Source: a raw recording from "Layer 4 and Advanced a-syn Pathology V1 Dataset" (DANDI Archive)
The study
Alpha-synuclein preformed fibrils, which seed Lewy-like aggregates, were injected into mouse primary visual cortex (V1). Neuronal calcium was then imaged in vivo, in layer 4 at 3-6 months and in another mouse line at a later stage.

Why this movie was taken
It is one of many runs collected to follow V1 activity after injection. Live Scnn1a-Cre:GCaMP8s mouse 1998, 6 months after injection; the file does not say whether it received fibrils or was a control. The run is labelled DG, read as drifting gratings; stimulus times are not stored. Two-photon imaging of GCaMP8s, mainly in layer 4 excitatory neurons: brighter when they fire; aggregates are not labelled. Left: fluorescence. Right: same field, dF/F against each pixel's 30th percentile in this clip, 0% black to +116% white; fine speckle is noise, embossed edges are tissue motion. Raw imaging 10 Hz, 4 frames averaged, so 0.4 s per frame; 150 frames, 0 to 59.6 s, from raw frames 422-1021 of 1500. Rigidly aligned (largest shift 1 px), resized, smoothed, fixed contrast. Brief events are blurred by averaging. Spatial scale not recorded; the view may be rotated or mirrored.

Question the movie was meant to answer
Which neurons in this field change in calcium during the visual stimulation run, when, and how are those changes arranged in space and time?

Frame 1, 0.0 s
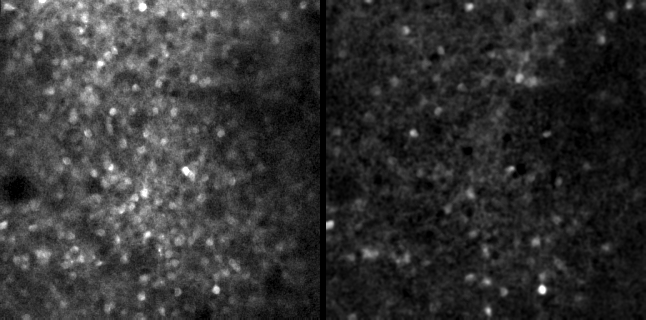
These are excitatory neurons of mouse primary visual cortex, mainly layer 4, the principal target of visual input from the thalamus. When such a neuron fires, calcium enters through voltage-gated channels and binds GCaMP8s, so its soma brightens, then fades as calcium is cleared. Layer 4 cells elsewhere in mouse V1 are often tuned to orientation or direction, so drifting gratings should recruit different subsets in turn. The run asks whether such activity persists six months after injection; this mouse may be a fibril animal or a control, and aggregates cannot be seen.

The network is already active in two ways. The haze between somata is raised across the whole field, about 10% above its typical level in this clip, which suggests shared activity in the surrounding dendrites and axons. On top of it, only a scattered minority of somata stand out, the strongest near the lower edge, plus a neighbouring pair in the upper part of the field. Most other labelled cells rise little more than the haze, and resting brightness does not predict which ones are firing. A few soma-sized spots lie below baseline, probably cells quieter than usual for this clip, although the bright-dark pair near the centre could partly be tissue motion. The round unlabelled gap at one edge is probably a blood vessel. Without stimulus times, this activity could be visually evoked or spontaneous.

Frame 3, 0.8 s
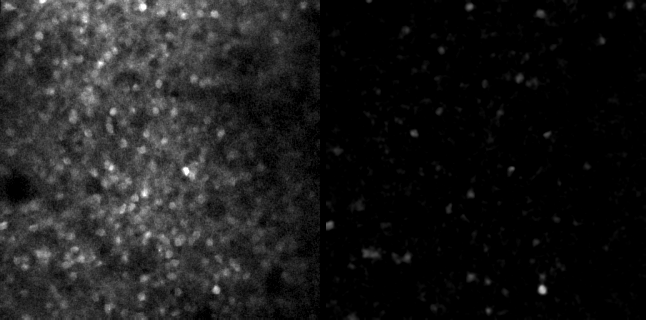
The network is coming down from a shared high: within 0.8 s the haze between somata falls by nearly a fifth, to about 10% below its typical level, and many active cells dim with it. That haze is mainly neuropil, the dendrites and axons around the cells, plus out-of-focus somata, so the fall probably reflects synchronous input or arousal-linked activity subsiding as calcium is cleared. Two successive drops suit GCaMP8s decay, but a small focus or illumination change could also dim everything at once.

Individual neurons do not simply follow the haze. The strongest cell, near the lower edge, stays about 80% above baseline, suggesting continued firing or a larger calcium load still clearing. The neighbouring pair in the upper field fades. One cell at the top edge, already well up at 0.0 s, loses about half its signal but is still roughly 30% above baseline at 0.8 s, so it too is active beyond the shared signal.

The earlier dark spots merge with the falling background only because the display stops at baseline. Those cells sink with the haze and stay about 10 to 20% below their own baselines, so they probably are quieter now than in much of the clip.

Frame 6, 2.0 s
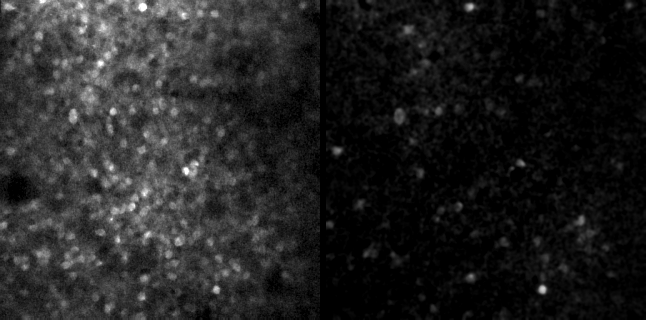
The network changes which neurons are active: the earlier group keeps fading to about 1.2 s, then a different, sparse set switches on. One cell near the vessel-side edge rises at 1.6 s and stays up. By 2.0 s a large oval soma in the upper part of that side has joined it, rising within one 0.4 s frame, along with a few scattered cells and a loose group in the lower part of the opposite side. The oval cell's rim is brighter than its centre, as expected if GCaMP8s is largely excluded from the nucleus, so this looks like real calcium entry into a soma.

Faint neuropil signal also returns, first on the vessel side, probably reflecting renewed local input, though it is close to the noise. The staggered onsets argue against a simple brightness change. A new grating could recruit differently tuned cells this way, but so could spontaneous activity. The strong lower-edge cell stays high throughout, more consistent with continued firing than slow clearance alone.

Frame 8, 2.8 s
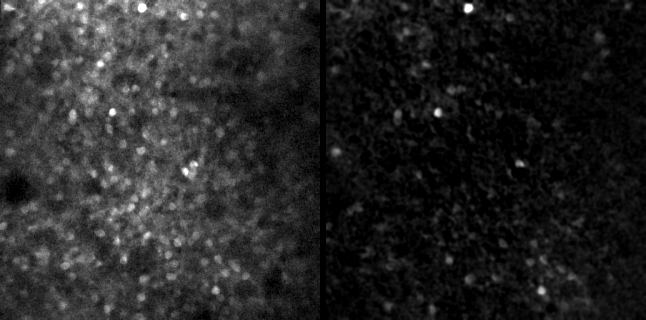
Activity now concentrates in a few neurons while most of the recent recruits relax. The top-edge cell, already raised, climbs at each step from 2.0 to 2.8 s, so its calcium is building up faster than it is cleared, as expected from continuing spikes. A compact soma in the upper field is only modestly raised until 2.4 s, then jumps by 2.8 s, suggesting a short burst.

The large oval cell instead fades slowly after its single-step rise, consistent with a brief discharge followed by clearance. The brightest member of the loose lower group also fades, while dim neighbours nearer the lower edge become clearer. That local turnover is less certain, because embossed texture at 2.8 s indicates slight tissue movement.

The strong lower-edge cell dims a little but stays elevated. The haze is also rising again, by about 4% from 2.4 to 2.8 s, so some shared drive is returning. It is far smaller than the somatic changes, and neighbours rise and fall independently within it, which argues for cell-specific drive on top of the shared signal. Different tuning could explain this, but so could spontaneous firing.

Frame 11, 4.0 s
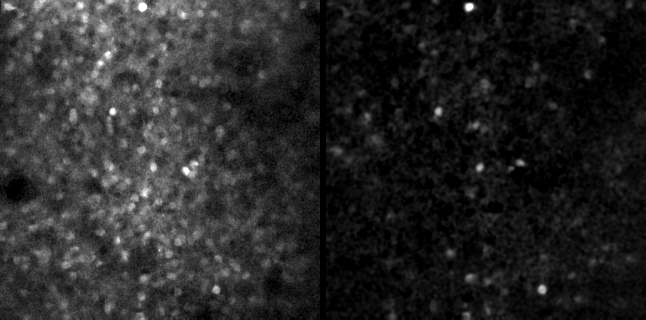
The active set keeps turning over one cell at a time, against a few neurons that stay on. A soma near the centre, at baseline through 2.8 s, starts to rise at 3.2 s and keeps building through 3.6 and 4.0 s, so it has probably begun firing repeatedly. A few dimmer cells between it and the compact upper-field soma follow, while the oval cell has lost about half its signal by 3.6 s and the loose lower group has largely subsided.

The compact soma goes on climbing to a peak at 3.6 s and is only a little lower at 4.0 s, so my "short burst" reading now looks too brief; spiking probably continued for about a second. The top-edge and lower-edge cells also remain high, suggesting sustained drive or intrinsically high activity.

The haze peaks across the field at 3.2 s, about 9% above its 2.4 s level, then eases by 4.0 s. The central soma is still rising as the haze falls, so its recruitment is not just a share of that signal. The staggered onsets favour cell-specific input, visual or spontaneous, riding on a modest shared one. The bright signal in the central pair has a dark edge beside it, so tissue motion may contribute there.

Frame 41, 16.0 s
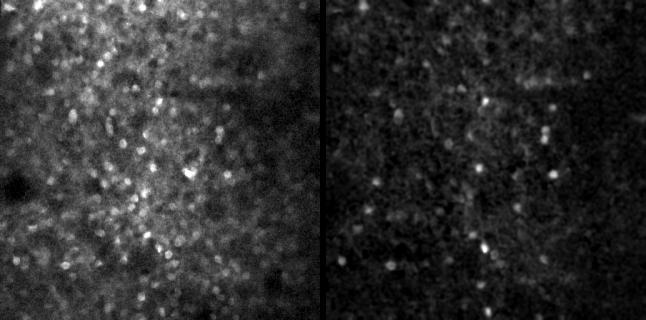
The network exchanges its active set more than once. From 6.0 to 7.2 s a cluster of somata around and below the centre switches on, led by one that goes from baseline at 5.6 s to very strong by 6.4 s. They then relax over the next few seconds, a shape that suits a strong burst followed by slower firing and clearance.

By 16.0 s the lower-edge and compact upper-field neurons are near baseline and the top-edge cell is only weakly raised. That weakens my suggestion that the first two are intrinsically highly active; the top-edge cell had been strong again near 11 s and at 14.8 s, so it probably fires in repeated bouts. The central soma is strong at 12.0 s, fades by 14.4 s, then rises again by 16.0 s, so clearance is followed by probable renewed spiking.

New recruits arrive in sequence. On the side opposite the vessel, one cell of a stacked pair is already up at 13.6 s and its partner matches it by 15.2 s, when an upper-field soma and a lower-field soma are also bright. A large oval soma, probably the earlier one, is active again.

The haze falls by 10 to 15% across the field at 4.8 s, 8.8 to 10.0 s and 14.0 to 14.4 s and recovers each time. This may be shared input waning and returning, though a brightness change could contribute. Returning cells could reflect changing gratings or spontaneous activity.

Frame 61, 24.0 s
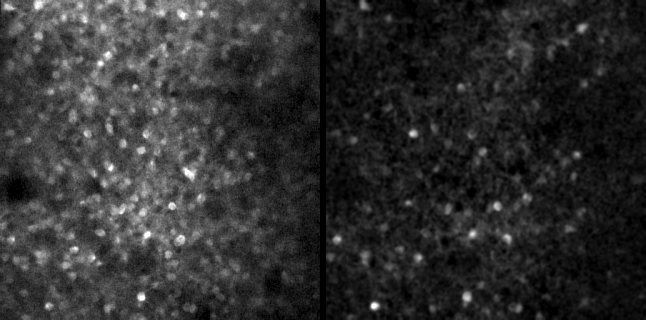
The active set turns over again, with one group spanning about 19 to 22 s and another forming by 24 s. The stacked pair has subsided by 20.0 s, while the central soma stays raised. An upper-central soma peaks at 20.0 to 20.4 s and fades as a nearby cell rises by 20.8 s, so their bouts overlap. A strong cell in the lower vessel-side field is also active.

Somata and haze dim together across the whole field at 17.6 to 18.4 s and again at 21.6 to 22.4 s, yet the same cells stand out above their surroundings, so this is not network silencing. With the earlier dips at 4.8, 9.6 and 14.0 s, these come about every 4 s. Such regular spacing does not fit random focus drift. It suggests shared input that waxes and wanes on a timed schedule, or a timed change in brightness.

After the second recovery, the central soma is near baseline. A different upper-central neuron climbs from faint at 23.2 s to strong at 23.6 s and stays up, while several lower-field cells join in steps, probably with fresh spiking. A changing grating could recruit them, but so could spontaneous activity.

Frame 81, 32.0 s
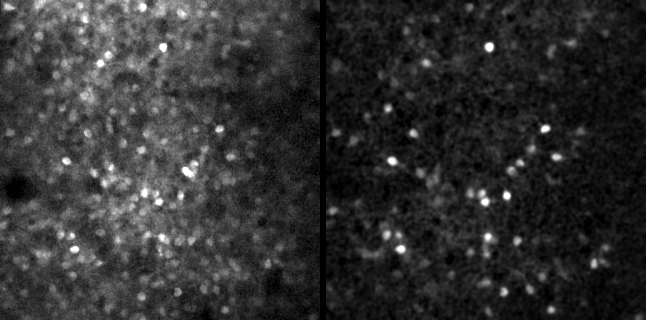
The network drops its 24 s ensemble and, after a field-wide dip, recruits a larger, more strongly active one. By 28.0 s the bright lower-edge cell is near baseline and the upper-central neuron has faded, while a different, weaker set is raised. Somata and haze then fall together by about 15% at 29.2 to 30.0 s.

The recruitment that follows is abrupt. As the haze recovers at 30.4 s, an upper-field soma, a touching central pair and lower vessel-side cells are already partly up, and by 30.8 s they are strong, many at around double their baseline. A neighbour of that pair jumps further at 31.6 s, and one soma ending a diagonal string becomes strong at 32.0 s. The haze rises only to its usual high, so these are large cell-specific calcium rises timed together with the shared recovery, as a common input reaching selectively responsive cells would give.

A shallower dip at about 26 s and this one keep the spacing near 4 s. The dimming is close to proportional to local brightness, whereas leaked monitor light would add a similar amount everywhere, so a leak fits poorly. A grating schedule could time both haze and recruitment, though no stimulus record confirms it. The upper-central neuron's return does not establish its tuning.

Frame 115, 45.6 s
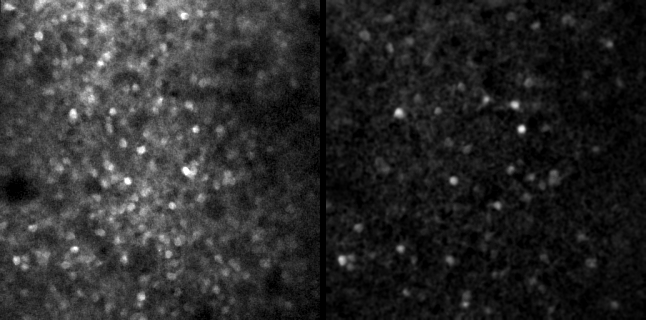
The network keeps part of its active set through several field-wide dips, then replaces most of it. Somata and haze dim at about 34 s, 37 to 38 s and 41 to 42 s, continuing a spacing near 4 s. An upper-field soma recruited at 30.8 s stays strong from 35 to 41 s, joined by a neighbour from 35.2 s, so single neurons can hold activity over more than one cycle.

Most other neurons strong at 32.0 s are near baseline by 41.6 s. A different upper-field pair is then raised: the compact soma of the opening seconds and one at the upper end of the earlier oval cell. At 42.0 s the field dims but this pair still stands out, so the dip is not simple silencing.

As brightness recovers, a soma opposite the vessel rises from partly up at 42.4 s to strong at 42.8 s and stays up, suggesting continued spiking. A lower vessel-side neuron, also strong at 32.0 s, peaks again before fading. A lower-central cell builds to about 44.0 s, then declines as another begins rising at 44.8 s, so recruitment is staggered. By 45.6 s the ensemble is smaller and weaker than at 32.0 s. Cells returning after dips could follow grating timing, though spontaneous state changes remain possible.

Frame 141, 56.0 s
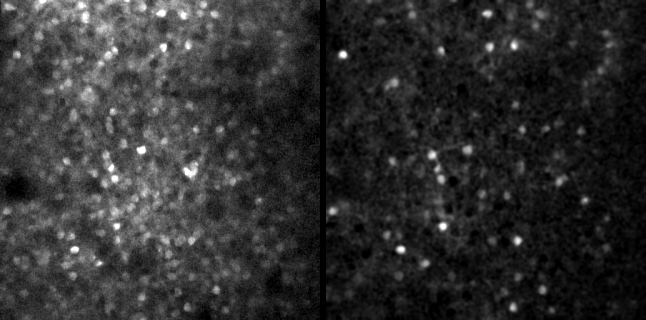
The network recruits a large ensemble and carries part of it through the dips. After a brief field-wide dim at 46.4 s, many neurons rise together at 47.2 to 48.8 s, including a touching pair in the upper field, somata near the centre and a cell opposite the vessel, several of them to double their baseline. Somata and haze fall at about 49 to 50 s and recover, and by 52.0 s an overlapping set is strong.

The field dims again from 52.4 s, stays low to about 54.4 s and recovers by 55.2 s. An upper vessel-side neuron and two lower-field neurons regain much of their earlier signal, which fits a shared fall overlaid on continuing or promptly renewed activity in these cells.

A soma near the centre, the one that rose at 20.8 s rather than the central soma of the first 20 s, rises through the dip itself, from faint at 53.6 s to strong at 54.4 s. It gains calcium while the field is dark, then weakens by 56.0 s. A lower-field neuron is newly strong at 55.2 s. An upper-field pair and a short string of central somata strengthen over 55.6 to 56.0 s, probably with fresh spiking. The dips remain about 4 s apart, suggesting timed stimulation, though no stimulus record confirms it.

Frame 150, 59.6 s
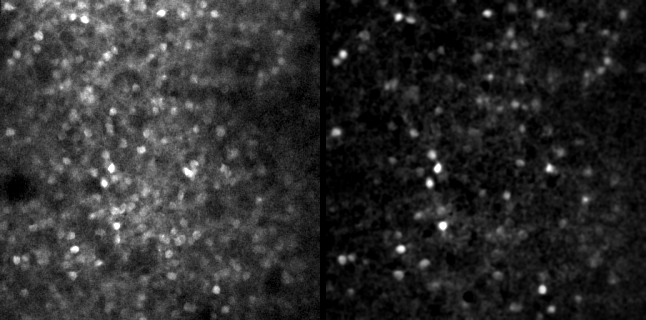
The network dims once more and then partly re-forms its ensemble, about 4 s after the previous dip. Somata and neuropil are low together at 56.8 to 57.2 s, yet the active cells keep standing out, again fitting a shared fall laid over ongoing activity. The dips have kept roughly this spacing through the run, so an external clock near 4 s, probably the stimulus, is likely but unrecorded.

As brightness recovers, neighbours diverge. In the central string, the top soma stays raised, the middle one strengthens by 59.2 s and the lowest fades, while an adjacent cell, not evident at 57.6 s, is strong by 58.4 s and holds. The neuron below them fades to near baseline by 58.4 s, then jumps between 59.2 and 59.6 s, probably a new burst. The upper-field pair subsides as vessel-side and top-edge cells join. Such turnover between close neighbours favours cell-specific drive, though visual and spontaneous causes remain unseparated.

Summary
Excitatory neurons of mouse V1, mainly in layer 4, receive visual input largely from the thalamus. Spiking lets in calcium that brightens GCaMP8s, which dims as calcium is cleared. Here a sparse, changing set of neurons is active throughout. Different cells rise and fade on their own schedules, such as the oval cell from 2.0 s, the compact upper-field cell by 2.8 s and a central cluster at 6.0 to 7.2 s. By 16.0 s most of the opening set has been exchanged. A larger set switches on together at 30.4 to 30.8 s, and the number of strongly active somata is about twice as high in the second half minute as in the first. Large sets follow at 47 to 49 s and 52 s, and the central string is strong at 59.6 s. Some neurons return: the oval cell at 16.0 s, the compact cell from about 35 to 46 s, the lower-edge cell from 50.8 s.

Over these bouts lies a field-wide dimming and recovery, with a period of 4.0 s and dips of about 10 to 15%. Active cells often stand out through dips, so dimming is not silencing. Moving gratings drive strong, widely coherent neuropil signals in layer 2/3 of mouse V1 [PMC5519560], so this rhythm is probably shared, stimulus-timed neuropil activity.

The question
Partly answered. The movie shows well which neurons change and when. Active cells are intermingled across the field, with only a weak tendency for near neighbours to be active together, as in the stacked pair at 15.2 s and the central string at 59.6 s. I see no travelling wave. In time, individual bouts ride on the 4 s rhythm. Neighbouring cycles share part of their active set, but cycles two or more apart share little on average, and no repeating sequence appears within the minute. The same 4 s period is the strongest one in most other grating runs I compared, but not in a spontaneous run from another mouse or in this mouse's run a month earlier. That supports stimulus timing of the shared signal without proving it. Without stimulus times, the movie cannot show whether gratings drive a given cell or what it prefers. With treatment unknown and aggregates unlabelled, it cannot show an effect of fibrils.

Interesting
First, a lower vessel-side neuron is silent until about 19 s, then recurs on most cycles, strongly from about 31 s, as the active population also grows. It could be slow recruitment by a state or gain change, or poor selectivity if gratings changed each cycle. The recurrence is clear; the cause is uncertain, and slow depth drift could mimic it. Align the full run to stimulus and running records, and check depth against a z-stack.

Second, the 4 s rhythm lowers the signal nearly in proportion to local brightness, with no lateral shift and little change in fine structure. Uniform monitor light leak or focus change therefore fits poorly, and shared neuropil activity fits best, though a timed change in laser brightness is not excluded. Record the laser power and stimulus clock, and repeat with a grey screen.

Third, neurons in the central string are strong together at 59.6 s but diverge from about 57.6 s. They might share some inputs without being locked together; confidence is low from one episode. Measure their trial-to-trial correlations after neuropil subtraction, against distance-matched pairs.

